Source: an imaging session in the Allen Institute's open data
# One drop of water rearranges inhibition in visual cortex for most of a minute

The mouse in this session was supposed to lick when a striped pattern changed. It almost never did. It sat still, and after every ten misses the apparatus gave it a free drop of water to keep it interested. Its failure produced an experiment that nobody had planned: about every two minutes, a resting animal was roused in the same way and then left to settle.

The inhibitory neurons of its primary visual cortex followed this cycle. Half became more active after a drop. A smaller group, concentrated near the cortical surface, was turned down and needed about 45 seconds to come halfway back. Throughout, the same population registered the changes that the mouse ignored, and held a steady record of which pattern stood on the screen.

## The cells and the experiment

Inhibitory neurons are a minority in cortex, but they govern when and where the excitatory majority can be driven. From other work, parvalbumin cells mainly inhibit cell bodies, somatostatin cells inhibit dendrites, and VIP cells mainly inhibit other inhibitory cells. Neurogliaform cells, common in layer 1, spread a slow inhibition over the dendritic tufts that receive long-range input. A shift of activity among these classes can therefore change which inputs the cortex listens to.

In this four-month-old female mouse, head-fixed and on restricted water, inhibitory neurons of all classes made the calcium indicator jGCaMP8s. A two-photon microscope followed them for an hour, 10.7 times a second, in eight planes from 41 to 309 µm deep, each 400 µm square. This covers roughly layer 1 to the bottom of layer 2/3. There were 778 cell bodies, after removing probable second views of the same cell. Their molecular classes are unknown. Activity is given as a percentage of baseline fluorescence, or in units of each cell's own standard deviation (SD).

The task was the first stage of the Allen Institute's change-detection training (Garrett and colleagues, eLife, 2020). A stationary grating stood on the screen for a median of 8.6 s and was then replaced by one at right angles. Of 329 changes at which the mouse could have earned water, it earned 11 and missed 318. It also received five free drops at the start and 30 later, a median of 111 s apart, each at a grating change. It drank these promptly, typically licking within 0.8 s. It hardly ran, but it licked or rocked the wheel for 16% of the hour. The pupil was not available, so arousal is inferred from behaviour.

## Water pushes two groups of cells in opposite directions

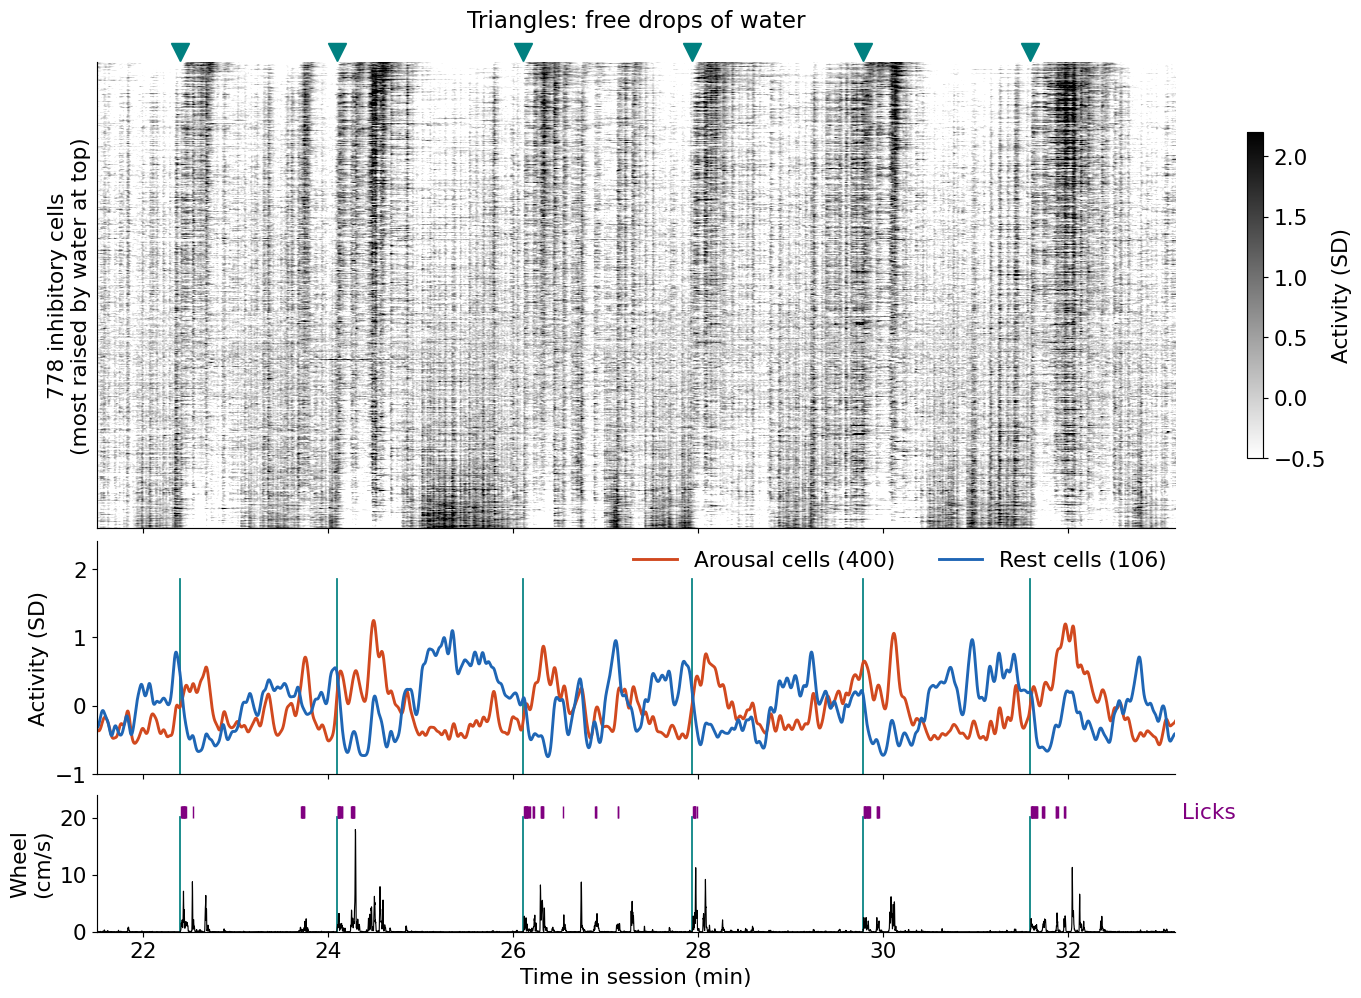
The figure shows twelve minutes of the session. After each drop the cells at the top become active and those at the bottom fall quiet. As the mouse settles, they trade places.

Across the 29 later drops with a full record, 400 cells (51%) were reliably more active 3 to 25 s after the drop than before it. Their median fluorescence rose from 9% to 28% above baseline. Another 106 cells (14%) fell, from 19% to 7%. I call them arousal cells and rest cells. They are the two sides of a continuous range, and the names describe activity only.

Each cell kept its role. Its response to the first 15 drops predicted its response to the last 14 with a correlation of 0.91. When the groups were chosen without the drop being tested, each moved in its expected direction on 27 of 29 drops. Grating changes without water produced a comparable lasting shift in just one cell.

Most of the suppression belongs to the cell bodies. In uncorrected fluorescence, 96 of the 106 rest cells dimmed, 72 of them reliably, while the mesh of fibres around 91 brightened. Rest cells also lay a median of only 28 µm from an arousal cell in the same plane, which makes a regional change in blood flow an unlikely cause.

Reward is known to activate most VIP cells across the cortex (Szadai and colleagues, eLife, 2022), and VIP cells are probably among the arousal cells. But a group that makes up half of all the inhibitory cells almost certainly includes other classes too.

## Arousal cells follow movement, but the shift outlasts it

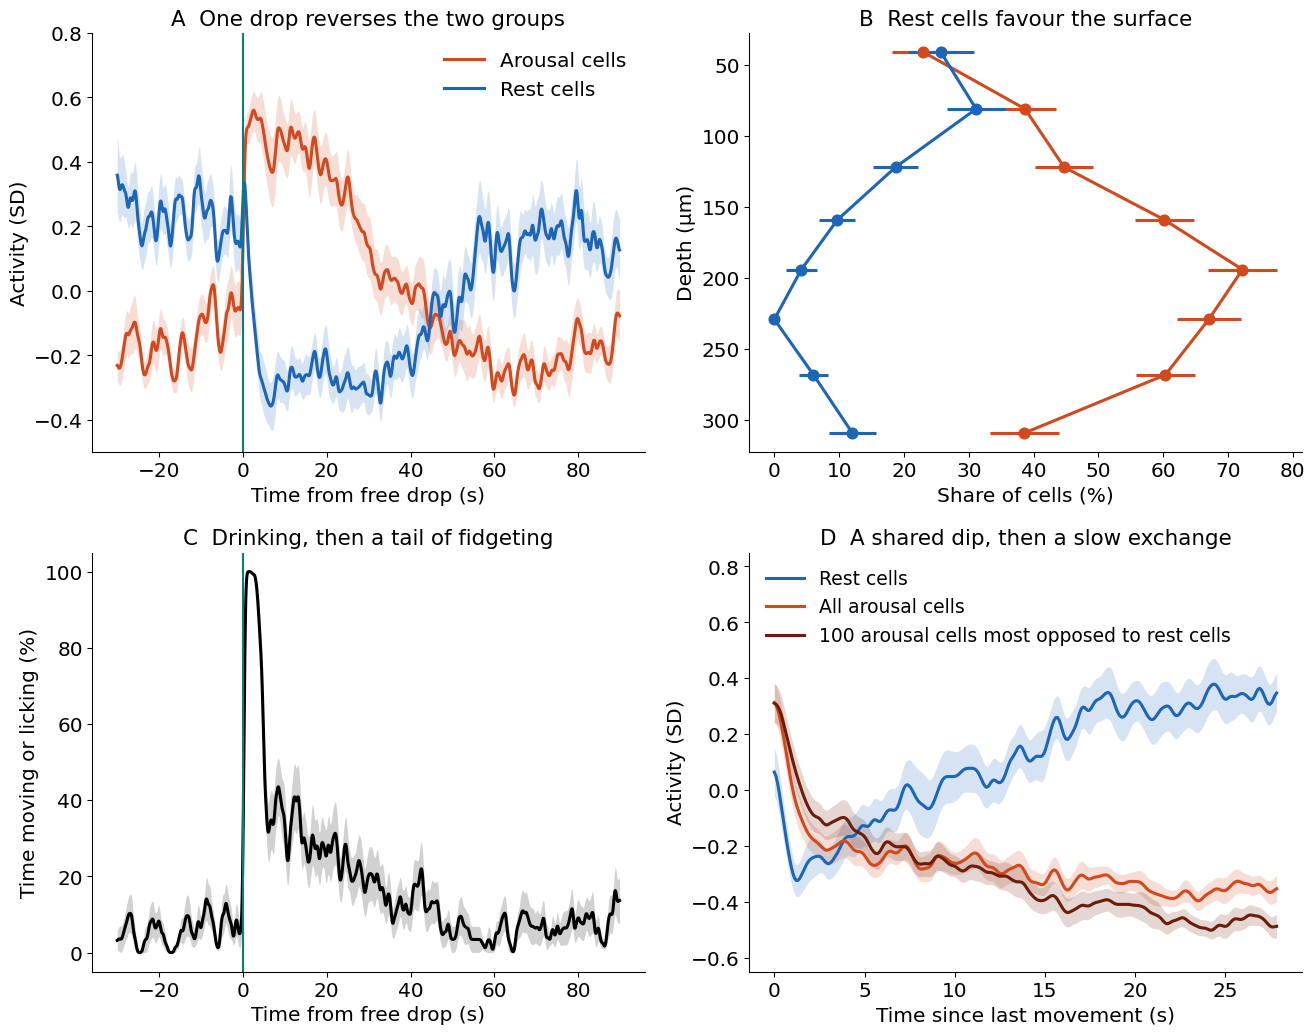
Drinking was largely over in 5 s. The arousal cells took 28 s to return halfway to their earlier level (95% interval 19 to 32 s), and the rest cells took 46 s (37 to 56 s). Panel A shows both, with standard errors shaded.

This need not be a lasting reward signal. Each drop left a tail of fidgeting (panel C), and the arousal cells followed it. Movement and licking over the preceding second or so predicted 57% of the variance in their mean activity, in stretches of the session held out for testing. A longer history of movement raised this to 66%. Knowing when water had come added nothing further, though water never came without movement. Spontaneous fidgets far from any drop recruited a similar set of cells, with a correlation of 0.65 between the two patterns.

Recent movement predicted only 7% of the rest cells' variance, the longer history 25%, and the addition of water timing 28%. They stayed about 0.5 SD below their earlier level even in motionless pauses 10 to 35 s after a drop, and were lower in 23 of the 24 cycles that had such pauses. Arousal cells stayed about 0.3 SD above theirs.

When the mouse entered a long spell of stillness (panel D), both groups first fell by about 0.4 SD within 1.5 s. Rest cells then climbed back with a loosely determined time constant of about 15 s, while arousal cells drifted slightly lower. Some arousal cells mirrored the climb. The 100 most opposed to the rest cells, chosen from other water cycles, sank a further 0.35 SD, also with a time constant of about 15 s.

Brief spontaneous fidgets did not switch the rest cells off. Unexpectedly, the cells rose one to two seconds *before* 25 of 30 such fidgets, by 0.34 SD on average, against 0.05 SD at comparable still moments. The surrounding fibres brightened then too, so the rise may belong to a wider event in the superficial cortex.

Two circuits fit these timings. The slow arousal cells could hold the rest cells down directly, or a slow modulator could push the two in opposite directions. Cholinergic axons in cortex show sustained activity during prolonged arousal (Reimer and colleagues, Nature Communications, 2016). Inhibitory subtypes that prefer rest express more inhibitory acetylcholine receptors (Bugeon and colleagues, Nature, 2022). My guess is that each drop starts a wave of acetylcholine, and that both groups recover as it ebbs.

## The balance between the groups depends on depth

Rest cells made up 28% of the cells in the two shallowest planes, at 41 and 81 µm (panel B above). At 194 and 229 µm they were almost absent: 3 of 163 cells. Arousal cells did the opposite, rising from 32% in the shallow planes to 71% in those middle ones. The profile of rest cells was the same among the brighter half of the cells, so poor visibility does not explain it.

The deepest plane broke the trend, with 12% rest cells. Only one of those ten cells was reliably suppressed in uncorrected fluorescence, so this deep group is doubtful. Most of the superficial group survived the same test.

Within a plane the rest cells were scattered. The nearest neighbour of a rest cell was another rest cell 21% of the time, against 20% by chance.

Layering without patches is what one would expect if the groups reflect cell types. Bugeon and colleagues found two superficial candidates that prefer rest: a subtype of putative neurogliaform cell, and a putative layer 1 type of VIP cell. If the rest cells here are neurogliaform, a drop of water would lift part of the slow inhibition from dendritic tufts, opening a window for feedback just after reward. This is speculation. Neither the cells' identities nor their targets were recorded, and the inhibitory fibres around them grew more active overall.

## From second to second, the two groups rise together

The two groups opposed each other only slowly. Over tens of seconds their mean activities had a correlation of −0.35. For fluctuations faster than about 5 s it was +0.61, even in a motionless mouse.

During stillness, and away from grating changes, the population surged about ten times a minute. Each surge lasted about 1.4 s, and most came 2.5 to 7 s apart, with little regular rhythm. Surges identified in one half of the cells raised the other half by 0.44 SD. About three quarters of those cells rose in any one surge, and 96% rose when surges were averaged, arousal and rest cells alike. No such surges remained when the cells' records were shifted in time relative to one another.

Activity was far from sparse. Most cells varied continuously around a working level. The median skewness of their activity was 0.6, and only 1% exceeded 3, a value that marks rare, isolated bursts.

Similarity hardly faded across the cortical sheet. Cells in the same plane had a mean correlation of 0.27 when less than 50 µm apart, and 0.23 when more than 300 µm apart. It faded somewhat more with depth. Cells lying roughly above one another and more than 200 µm apart had a correlation of 0.15, against 0.21 for neighbours within those same upper and lower planes.

The probable arrangement is a shared fast drive from the surrounding excitatory network, on top of which a slower signal sets each cell's level. Leftover fluorescence from neighbouring fibres could inflate the positive correlations: subtracting the fibres' signal in full lowers the fast correlation between the groups to about +0.4.

## The cortex registers the changes that the mouse misses

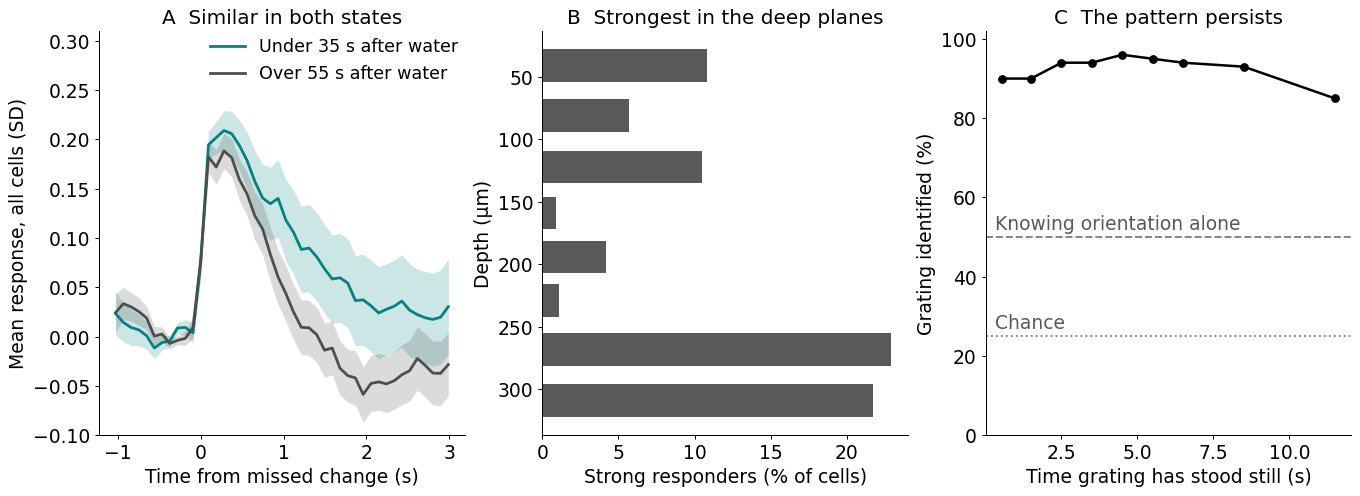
The 318 missed changes excited 478 cells (61%) and suppressed 54 (7%). The typical response was small, about 7% of baseline fluorescence in the excited cells. Among strong responders, those exceeding 0.5 SD, it peaked within about 0.4 s and had halved by 1.5 s. In the median cell, the gratings predicted only 4% of the variance in activity, against 16% for movement.

Together, however, the cells were nearly infallible. Half a second of population activity distinguished a change from no change on 98% of held-out trials. Accuracy was 98% within 35 s of water and 97% more than 55 s after it. The mean response was also similar in the two states, 0.20 and 0.17 SD, a difference within the noise (panel A). Nor did it habituate. In excited cells it grew, from 0.25 SD in the first quarter of the session to 0.35 SD in the last.

The visual response had its own depth profile (panel B). Strong responders made up 22% of cells at 268 and 309 µm, against 6% above. The median cell in those two planes brightened by 10%, against 2% higher up. These deep cells probably receive more direct input from layer 4 and the thalamus.

The mouse's failure therefore did not come from a lack of signal in this part of cortex. It more likely lay in motivation, or in a link between change and licking that had not yet formed. Eight of its 11 earned rewards came within 30 s of earlier water, when it was more inclined to lick anyway.

## The cells keep reporting a grating while it stands still

After the brief response had passed, the cells went on reporting the grating. Between 3 and 6 s after a change, 75% of them distinguished among the four gratings used, and the population identified the right one on 96% of held-out trials. Thirty randomly chosen cells managed 82%. Accuracy was still 93% in the ninth second (panel C above).

That is surprising, because the four gratings had only two orientations. By the usual convention, 0° and 180° are vertical and 90° and 270° are horizontal. Turning a stationary grating through half a circle can change only where its light and dark bars fall. Yet 56% of cells distinguished the two horizontal gratings, and 24% the two vertical ones. For comparison, 45% distinguished horizontal from vertical.

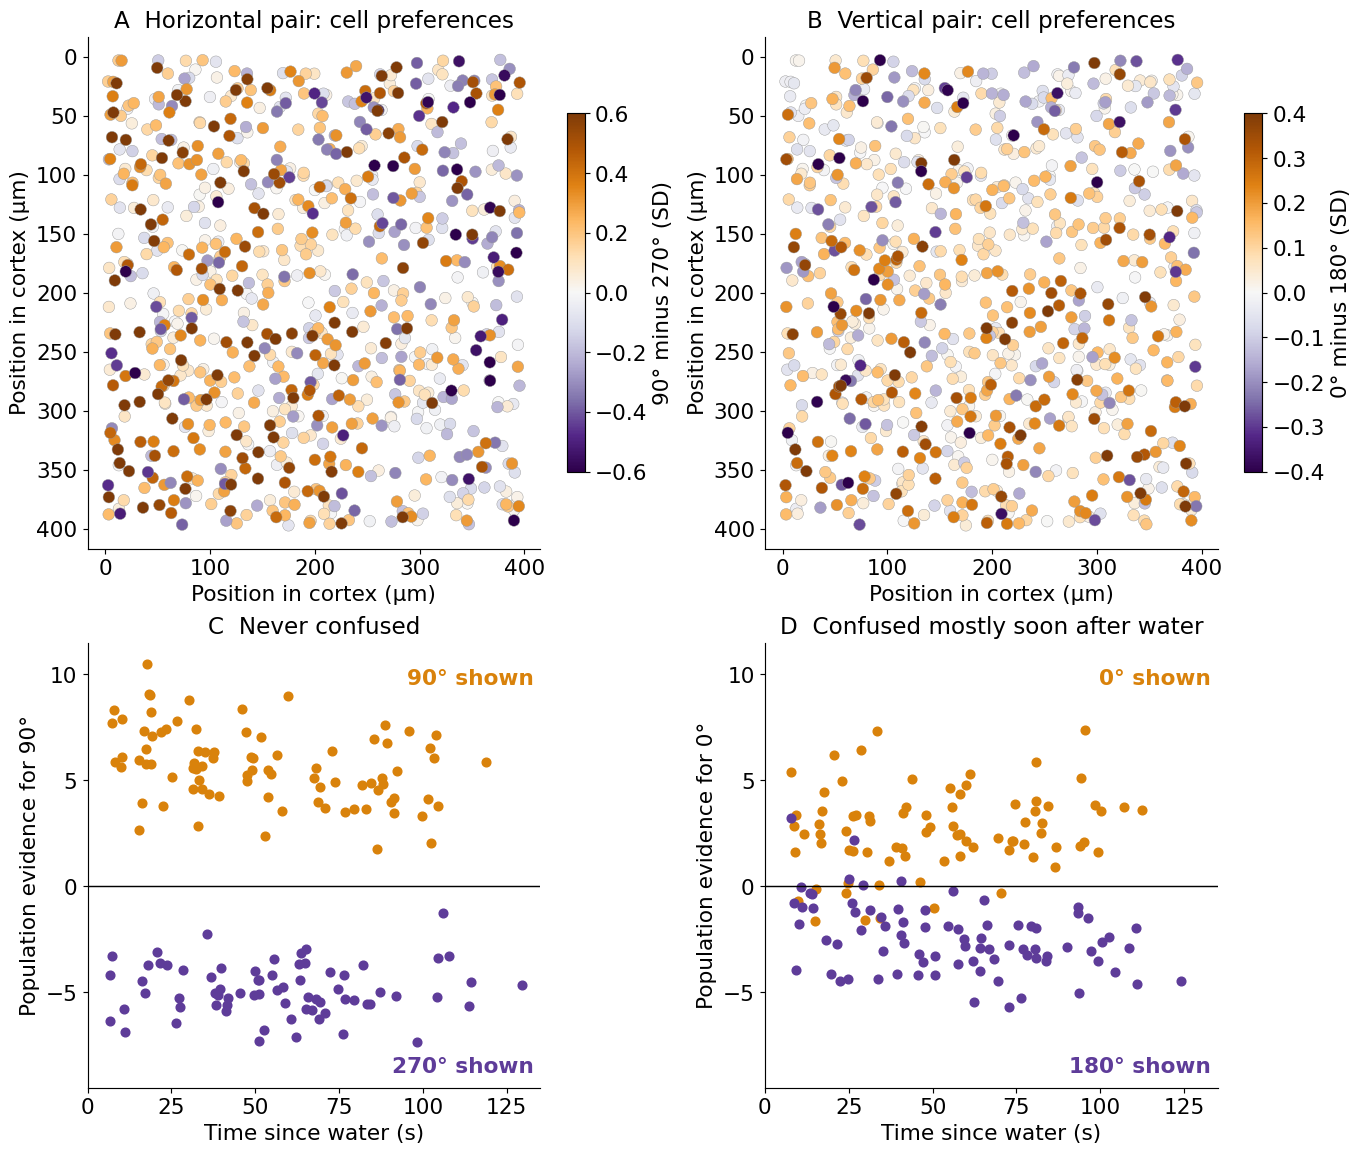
These preferences were loosely mapped across the cortex (panels A and B, all depths overlaid). In the left third of the field, cells preferring 90° outnumbered those preferring 270° by 135 to 26. In the right third the count was 61 to 61. Preference within the vertical pair changed along a different direction, 92° from the first (95% interval about 70° to 120°). Both gradients appeared in each half of the session and exceeded all 500 shuffles of cell position. They were weak, though. Position explained only 7% and 4% of the differences among cells, and the deepest plane did not follow the first gradient. The surrounding fibres showed both gradients more strongly, but the cells kept them when that signal was subtracted in full.

Two perpendicular gradients are what the cortical map of visual space predicts. Horizontal bars vary along one axis of that map, and vertical bars along the other. The likely explanation is that each inhibitory cell keeps receiving input that depends on whether a light bar, a dark bar or an edge covers its part of the scene. The images themselves were not available, so the shift of the bars is an inference. If it is right, inhibition carries a coarse copy of an unchanging scene for many seconds.

## After water, only the vertical gratings become harder to tell apart

Arousal is generally found to improve visual coding, and the distinction between horizontal and vertical did widen after water, by a factor of about 1.4 (95% interval 1.0 to 1.9). Yet the population identified the exact grating better when the mouse was at rest: 99% correct long after water, against 90% soon after it.

The errors were all of one kind (panels C and D). In 317 trials the population never mistook the orientation, and it never confused the two horizontal gratings. All 13 errors were confusions within the vertical pair. They occurred on 10 of 53 vertical trials within 35 s of water, and on 1 of 78 more than 55 s after it (p about 0.006, in an unplanned comparison). They were spread over nine different water cycles.

The vertical pair gave the weaker signal to begin with, but weakness alone does not explain this. Read from just ten cells, the horizontal pair was also hard to tell apart, yet water made no difference: 16% errors soon after it and 17% long after.

My guess is that the cause lies in the eyes. Head-fixed mice make saccades almost entirely in the horizontal direction (Zahler and colleagues, eLife, 2021). A sideways shift of gaze moves vertical bars onto different receptive fields but leaves horizontal bars where they were. A roused mouse that looks around would blur just the distinction that was blurred here, while its cortex reported the retinal image faithfully. Errors were no more common when the wheel was moving, however, and only eye tracking could test the idea.

## What this session adds

This is one hour in one mouse, and calcium is an indirect measure of firing. Within those limits, it shows that inhibition in visual cortex swings widely in an animal that hardly runs. Five microlitres of water, with the drinking and fidgeting that followed, shifted activity from a superficial group of inhibitory cells to a larger, deeper one, and the shift persisted through pauses in movement. The average response to visual change held steady across these swings. Early in training, then, a reward arrives in a cortex that already represents the stimulus well, and leaves its inhibitory cells in a different state for the next several trials.

